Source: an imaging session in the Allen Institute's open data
# Familiar pictures hold down most inhibitory cells in a patch of visual cortex, and one picture does so only loosely

A picture flashed at a mouse might be expected to excite the inhibitory neurons of its visual cortex. In this mouse each flash did lift their average signal a little. A larger signal showed in the grey intervals between flashes, where the inhibitory population rested at a level set by whichever picture was repeating. The highest and lowest picture differed by about ten times the brief rise in fluorescence with a flash, and six cells in ten favoured the same one of the eight pictures.

That favourite may be the picture that suppresses least. Two thirds of the cells became more active when a flash was left out, and most of these stayed active for minutes once the pictures stopped. The simplest reading is that familiar pictures keep most of these inhibitory cells down, some pictures more firmly than others. Movement supplied a second, nearly independent control.

## The circuit and the experiment

Cortical inhibitory neurons come in several families. Parvalbumin cells inhibit the cell bodies of excitatory neurons, and somatostatin cells inhibit their dendrites. VIP cells, named for a peptide they contain, mainly inhibit somatostatin cells and are inhibited in return. Layer 1, just under the surface, has its own slow-acting inhibitory cells. Because these families restrain one another, a stimulus that excites one can quieten another.

Here all the families were targeted together with the calcium indicator jGCaMP8s, in a six-month-old male mouse. A two-photon microscope followed 553 cell bodies in a 400 µm square of primary visual cortex, at eight depths from 39 to 328 µm, about 9.5 times a second. The family of each cell is unknown. Activity is given as fluorescence above the cell's baseline (% ΔF/F), and differences as percentage points.

For an hour the mouse watched natural pictures from the standard training set, which should by this stage have been familiar. Each flash lasted 250 ms and was followed by 500 ms of grey. One picture repeated for a block of typically 10 s, and licking when it changed earned water. About 4% of flashes were omitted. Five minutes of steady grey came before and after the task, and a short repeated film ended the session. Pictures are named below by their catalogue numbers.

The mouse was a modest and impatient performer. It ended 64% of trials by licking early. In the first 50 minutes it caught 59% of changes and licked to 2 of 24 sham changes; after that it all but gave up. It mostly sat, with occasional slow walks on its wheel.

## The repeating picture sets a standing level of activity

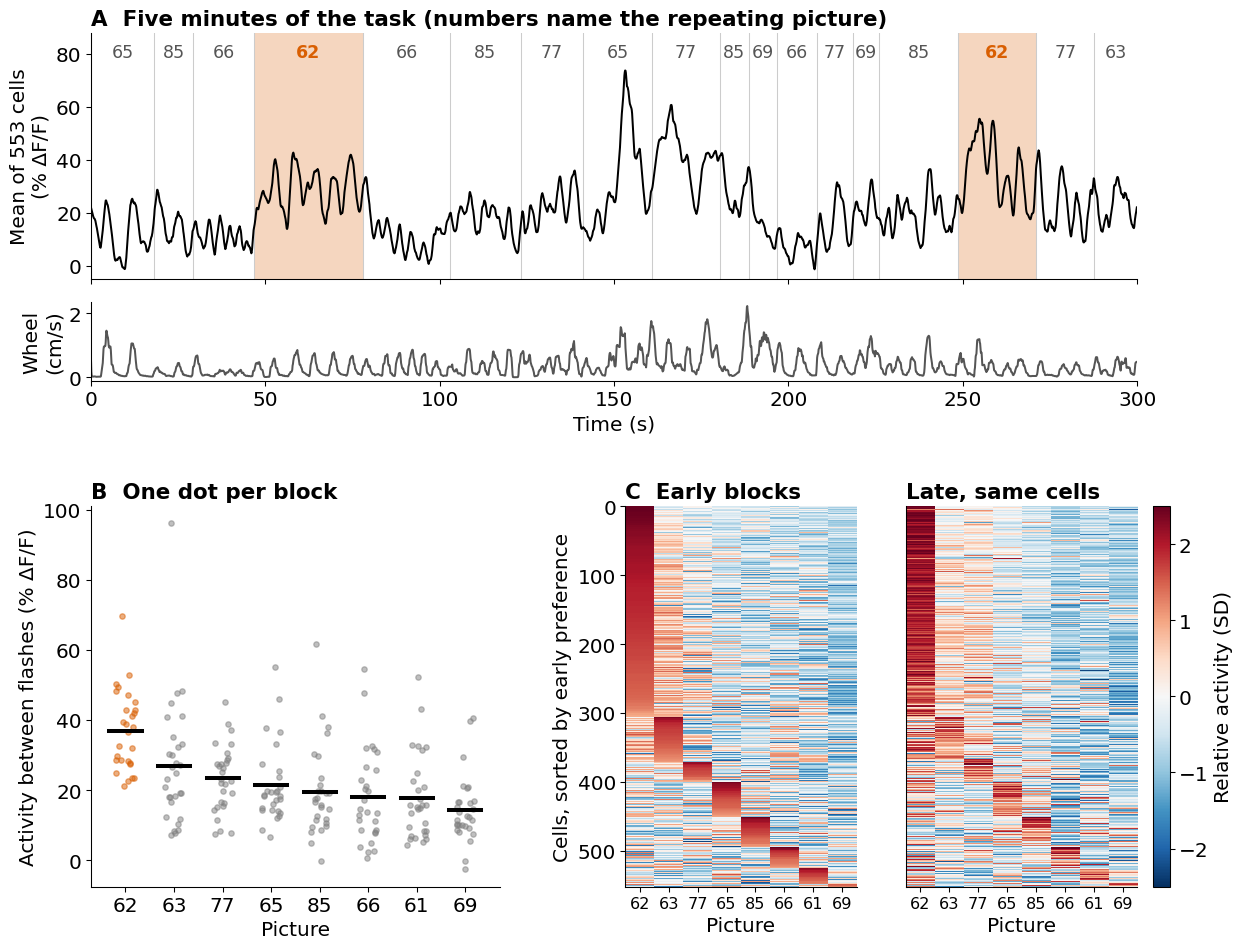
Between flashes, with the screen uniformly grey, the population averaged 37% ΔF/F during blocks of picture 62 and 14% during blocks of picture 69. The other six pictures gave 18 to 27% (panel B). A repeated flash added only about 2 points to this level. Slow calcium flattens brief responses, however. In firing inferred by allowing for its decay, the difference between pictures was only one to two times the swing with each flash.

Picture identity accounted for 22% of the variation among 229 blocks, against at most 10% when the sequence of pictures was shifted in time. It affected 94% of individual cells. In all, 340 cells (61%) were most active with picture 62. Cells that fluctuate together can agree on a favourite by accident, but the same picture won separately in the early blocks (55% of cells) and the late ones (63%; panel C).

The mouse's movements did not explain this. Neither wheel speed nor licking differed reliably among pictures. Picture 62 exceeded picture 69 when the mouse was still and not licking (29% against 11%) and when it walked (46% against 21%). Nor was it stray light from the neuropil, the mesh of labelled fibres around each cell: with that signal subtracted in full, 58% of cells still favoured picture 62.

Such agreement suggests a common input. Neighbouring cells see nearly the same part of the screen, so a property of that part of each picture could set the level for all of them. A patch of cortex looking elsewhere might well have another favourite.

## Two thirds of the cells rise when the pictures pause

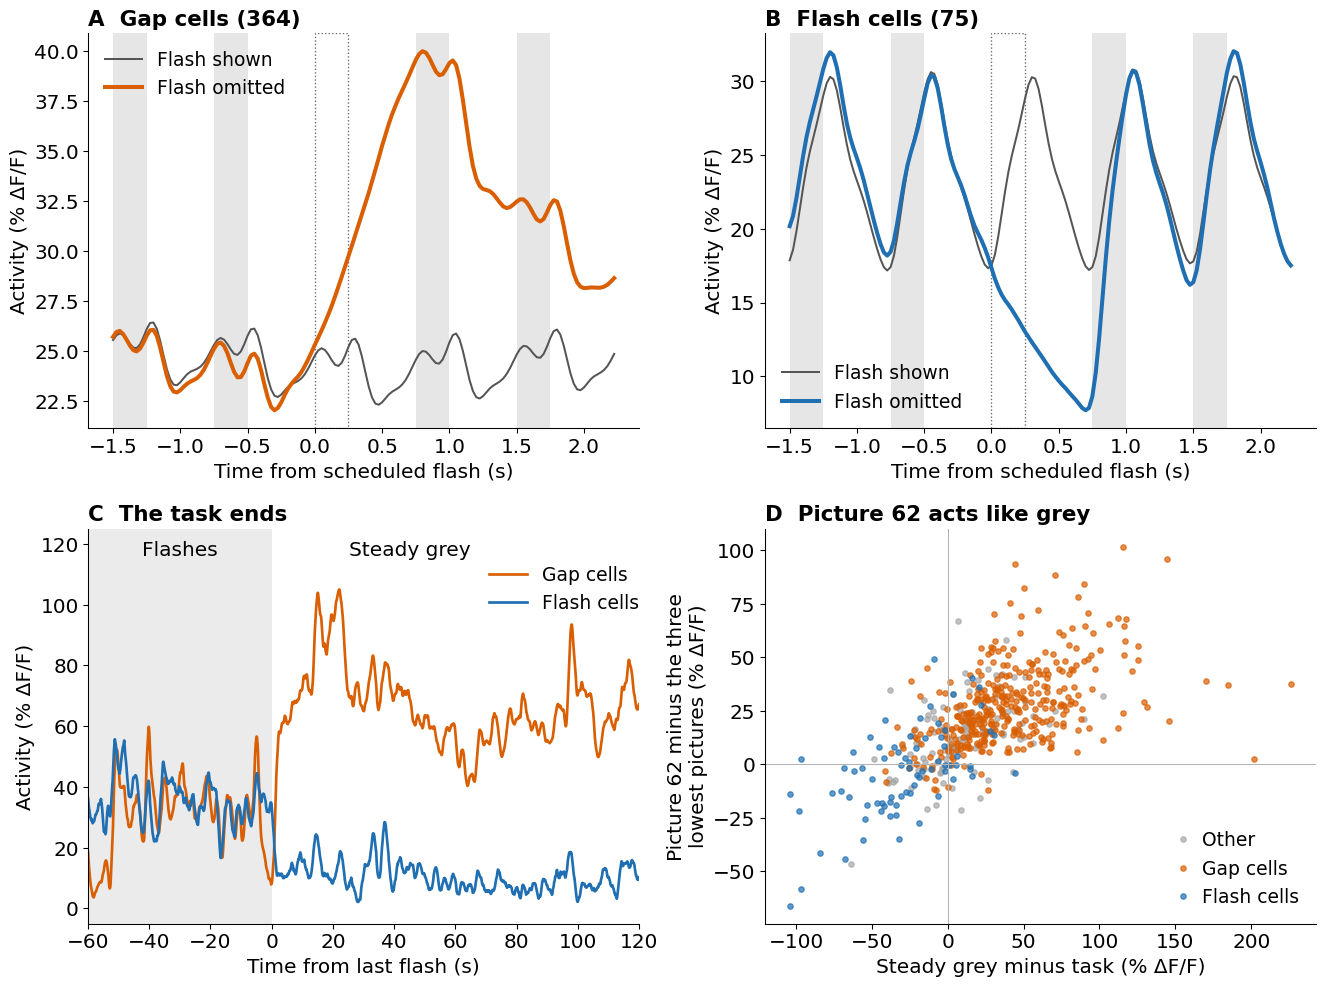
Omissions divided the population. In 364 cells (66%, or 61% with neuropil fully subtracted), called gap cells here, activity climbed when a flash failed to come, from 22% to 40% ΔF/F in about a second (panel A). In 75 cells (14%), the flash cells, activity pulsed with each picture and sank without one (panel B). The two groups are sides of a continuum, but each cell's place on it was dependable, correlating at 0.96 between alternate omissions. The climb was as large in a still mouse, and after the mouse had given up the task.

The climb did not wait for the missing flash. It began about 0.2 s after the previous picture went off, and it began in every ordinary interval too, only to be cut short by the next picture. It did steepen around the time the flash was due, from 11 to 19 points per second, so a contribution from expectation cannot be excluded.

The end of the task was in effect a single omission lasting five minutes (panel C). Gap cells went from 27% in the last two minutes of flashes to 67% in the first two of grey, and 90% of them rose. They were still at 51% near the end of the grey period. Flash cells fell from about 40% to 10%. The wheel was almost motionless on both sides of this step. Surprise should not last for minutes, so release from suppression is the more natural explanation.

One observation does not fit neatly. During the grey screen before the task, gap cells averaged only 24%, about the same as their task average of 25%. Grey alone therefore does not guarantee high activity. An hour of stimulation may leave a rebound, or arousal may have differed. Slow drift in brightness, up to 18% in the deeper planes, also weakens any comparison made an hour apart.

Other work has shown that VIP cells in this task are suppressed by familiar pictures and ramp up during omissions (eLife 2020, PMC7043888). Electrical recordings find that visual cortical firing ramps straight through an omission, with no distinct response at the expected moment (Science Advances 2025, PMC12094227). What stands out here is how widespread the pattern is. VIP cells are a minority of inhibitory neurons, so other families probably share it.

## The favourite picture comes closest to a blank screen

The cells that rose most when the pictures ended tended to be those that most favoured picture 62 (rank correlation 0.66; panel D above). The relation held, at 0.56, after allowing for each cell's overall signal size and using only early blocks to measure preference. Picture 62 was the favourite of 76% of gap cells but only 16% of flash cells. Late in the session, with the mouse still, gap cells sat at 11% with picture 69, 48% with picture 62 and 57% with no picture at all.

In standing level, then, picture 62 was most of the way to an empty screen. Yet its flashes still checked the gap cells: leaving one out raised them by 10 points, against about 14 for the other pictures.

A known circuit could produce this. Somatostatin cells prefer high contrast, whereas VIP cells are suppressed by it (eLife 2020, PMC7591255). In auditory cortex, somatostatin cells also strongly inhibit layer 1 cells (Neuron 2018, PMC6226614). My guess is that the flash cells include somatostatin cells, and that picture 62 offers little contrast in the region they see. The pictures themselves were not available to check.

The evidence for such a direct seesaw is weak. In its favour, picture 62 drove flash cells by only 5 points per flash, against 12 for their best picture. But picture 85 drove them just as weakly and left gap cells at 18%, far below the 45% of picture 62. Across all eight pictures, flash-cell drive did not reliably predict gap-cell level (p = 0.4). From one flash to the next, cells of the two groups even fluctuated together (correlation 0.20). The suppression may come from particular flash cells, from deeper cells out of view, or from a withdrawal of excitation.

## A change of picture briefly recruits nearly everyone

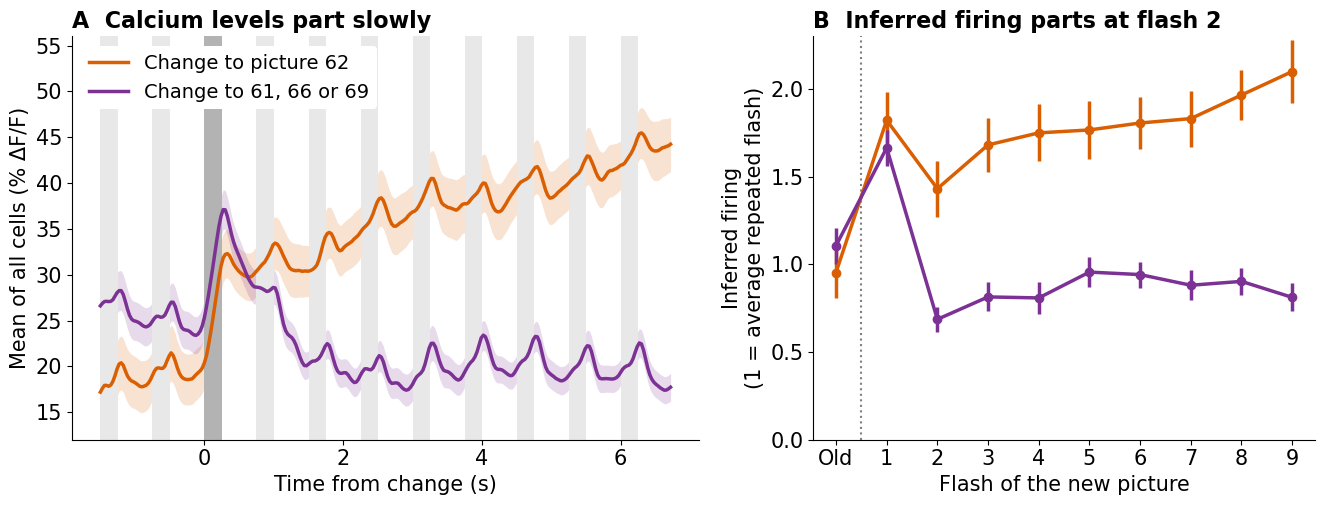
The first flash of a new picture raised the population by 10 points, against 2 for a repeat. The response was larger in 84% of cells, and only one cell responded reliably less. The burst was of similar size for all eight pictures, between 8.5 and 12 points. A likely source is excitatory cells that have not yet adapted to the new picture. Even gap cells joined in, rising by 8 points, compared with 5.5 over the same interval of an omission. That margin shrank with neuropil fully subtracted, so much of their rise could be a brief lapse of suppression.

The burst depended only modestly on the animal's response. It was 12 points for changes the mouse reported, 9 for those it missed, and still 9 in the last ten minutes, when it had largely stopped working. The extra part could reflect preparation to lick. The population's level just before a change did not predict whether the mouse would catch it.

After the burst, the standing level took about four flashes, or 3 s, to come close to its new value, and with picture 62 it crept up for a few seconds more (panel A). This resembles a memory building up, but much of it is probably the slowness of calcium. In flash cells deprived of a flash, the signal decayed with a time constant of about 0.9 s, longer than the flash cycle. Firing inferred by allowing for this decay was similar across pictures during the first flash cycle, but showed about 80% of the eventual difference in the second (panel B). The circuit appears to switch within two or three flashes.

## Movement is a second control, with a long aftermath

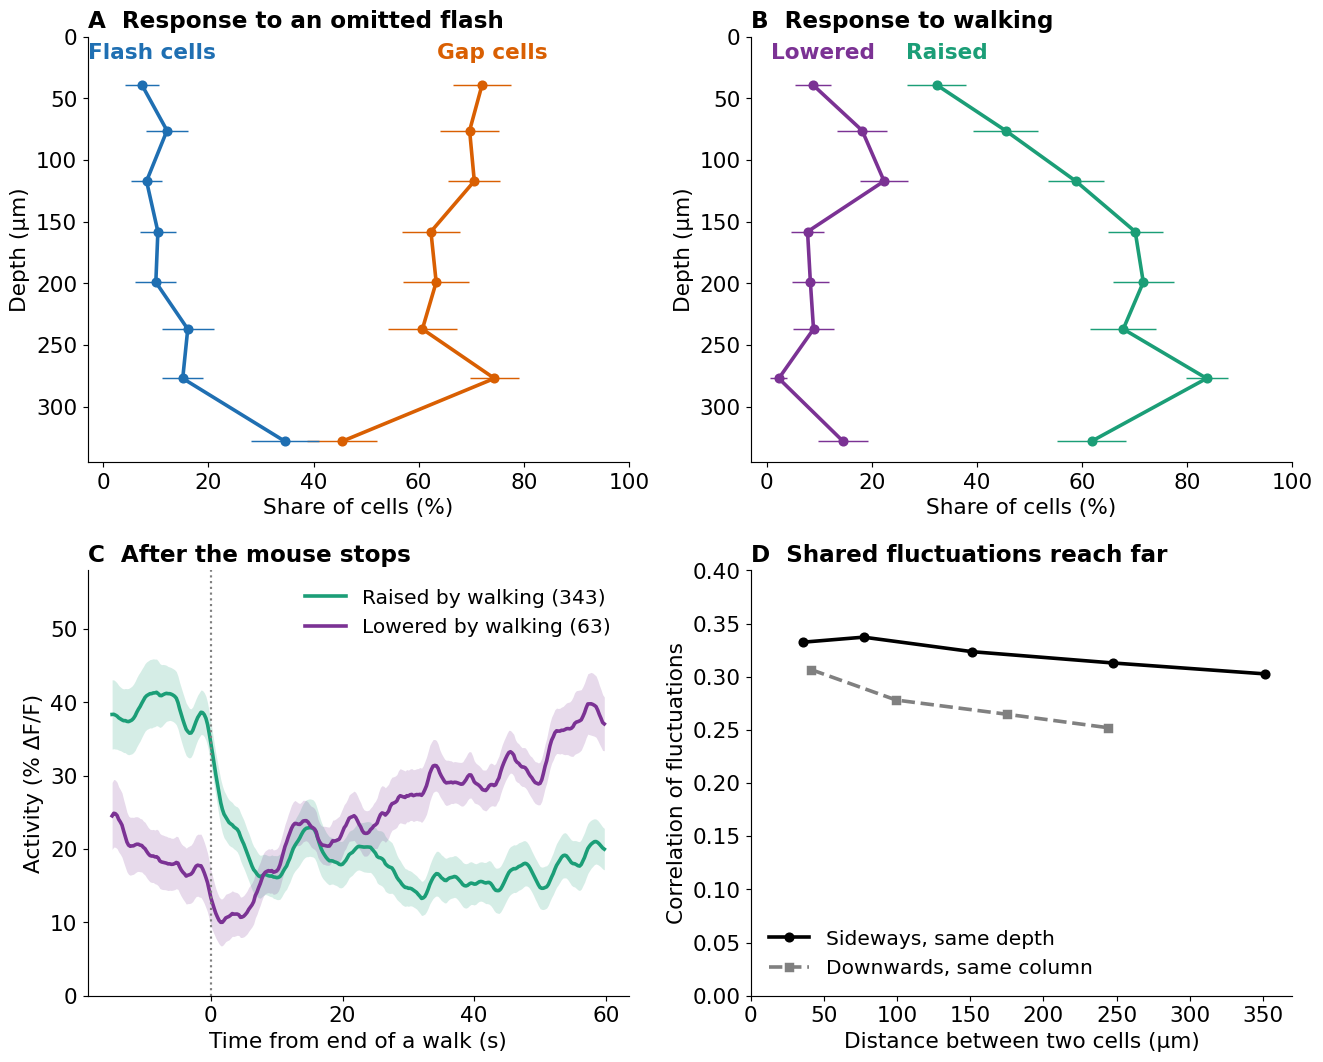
The mouse took 28 walks, averaging only 2 cm/s and filling a fifth of the task. That was enough to raise 343 cells (62%) from 18% to 44% ΔF/F. Another 63 cells (11%) fell, from 32% to 17%. The neuropil around those 63 brightened slightly during walks, which argues against a general dimming of the image, though fewer than half fell reliably before its light was subtracted.

Walking and pictures acted almost independently. A cell's response to walking was stable between halves of the task (correlation 0.93), yet said almost nothing about its preference for picture 62 (0.09). On held-out stretches of the task, movement and licking predicted 31% of the variation in the population's level between flashes. The picture predicted 18%, and the two together 52%.

The cells that walking raised and lowered kept different time (panel C). The raised cells dropped back within about 10 s of a stop. The lowered cells sank further, to about 10%, then recovered to about 25% after 20 to 30 s and nearly 40% after a minute. A mouse that has been sitting for ten seconds and one that has been sitting for a minute thus have a different balance of inhibitory cells at work.

Even fidgets mattered. Between walks the mouse twitched the wheel about every 4 s, usually around a lick. With these twitches the population rose by about 8 points, and 89% of cells took part. They contribute to the ripple in the first figure.

Inhibitory subtypes are known to differ in whether they favour running or rest, in step with their gene expression (Nature 2022, PMC9279161). A slowly clearing neuromodulator such as acetylcholine or noradrenaline could explain the minute-long recovery. That is a guess, and blood flow may contribute to the early dip, when the neuropil also dimmed by 4%.

## Depth matters more than sideways distance

The balance between the two controls shifted down the column (panels A and B above). Near the surface, cells were governed more by pauses in the pictures than by walking. At 39 µm, in layer 1, 72% were gap cells but only 32% were raised by walking. The share raised by walking grew to 84% at 277 µm, before falling to 62% in the deepest plane.

That deepest plane, near the top of layer 4, was the most driven by pictures. Flash cells made up 35% of it, against 7% at the top. The average flash response grew from 1 to 4 points between the top and bottom planes, while the average omission response shrank from 11 to 2. This fits the arrival of thalamic input around layer 4. The excess of deep flash cells emerged only once neuropil light was subtracted, so it is less secure than the walking gradient, which appeared either way. Picture 62 was the favourite at every depth, in 49 to 69% of cells.

Sideways distance made little difference (panel D). With the picture's effect removed, the fluctuations of two cells at one depth correlated at 0.33 when they lay within 50 µm, and at 0.30 when more than 300 µm apart. Vertically, the correlation fell from 0.31 at about 40 µm to 0.25 at about 240 µm. Similarity of picture preference also declined gently, from 0.38 to 0.30 across the field. Cells stacked in neighbouring planes were barely more alike than other nearby pairs, so double counting is an unlikely cause.

A single shared fluctuation carried 32% of the variance and moved 98% of cells in the same direction. This is what widely broadcast inputs would produce, with the mixture of cell families at each depth perhaps deciding how they are received.

## The cells are broadly tuned, yet individual and stable

These cells were far from sparse. On a scale where 0 means equal firing to all pictures and 1 means firing to only one, the median cell scored 0.20, and only 2% exceeded 0.5. Depending on the threshold, the typical cell produced about five clear calcium surges a minute, each about 1.1 s wide and 70 points high. These are probably bursts or swells in ongoing firing, too long and large to be single spikes.

Nevertheless each cell had its own profile. Its standing levels across the eight pictures correlated at a median of 0.87 between early and late blocks, compared with 0.34 between different cells. The figure was still 0.81 after removing the profile that all cells shared. The same favourite was kept by 72% of cells, against 38% expected from the common bias alone, even though the mouse went from working to idle. The small flash responses were less consistent, at 0.50, partly because they are harder to measure.

Together the cells identified the picture in 99.5% of held-out grey intervals. They still did so in about 95% of omissions, more than a second after the picture had last been visible. Lingering calcium could carry much of that information, so it does not demonstrate persistent firing. It does show that a population dominated by one shared signal keeps stable private differences, probably because each cell draws on a fixed and slightly different set of excitatory neighbours.

## What this session can and cannot say

This is one patch of cortex in one mouse on one day. The pupil was not measured here, so arousal without movement remains a possible contributor. Calcium imaging probably under-reports the brief responses of fast-spiking cells, and excitatory cells were not recorded, so more active inhibitory cells need not mean a more inhibited cortex. With no unfamiliar pictures for comparison, the session also cannot show that the suppression was learned.

It does show that the grey interval between flashes is no neutral baseline. For most of these inhibitory cells, the level in that interval was itself a response to the picture.

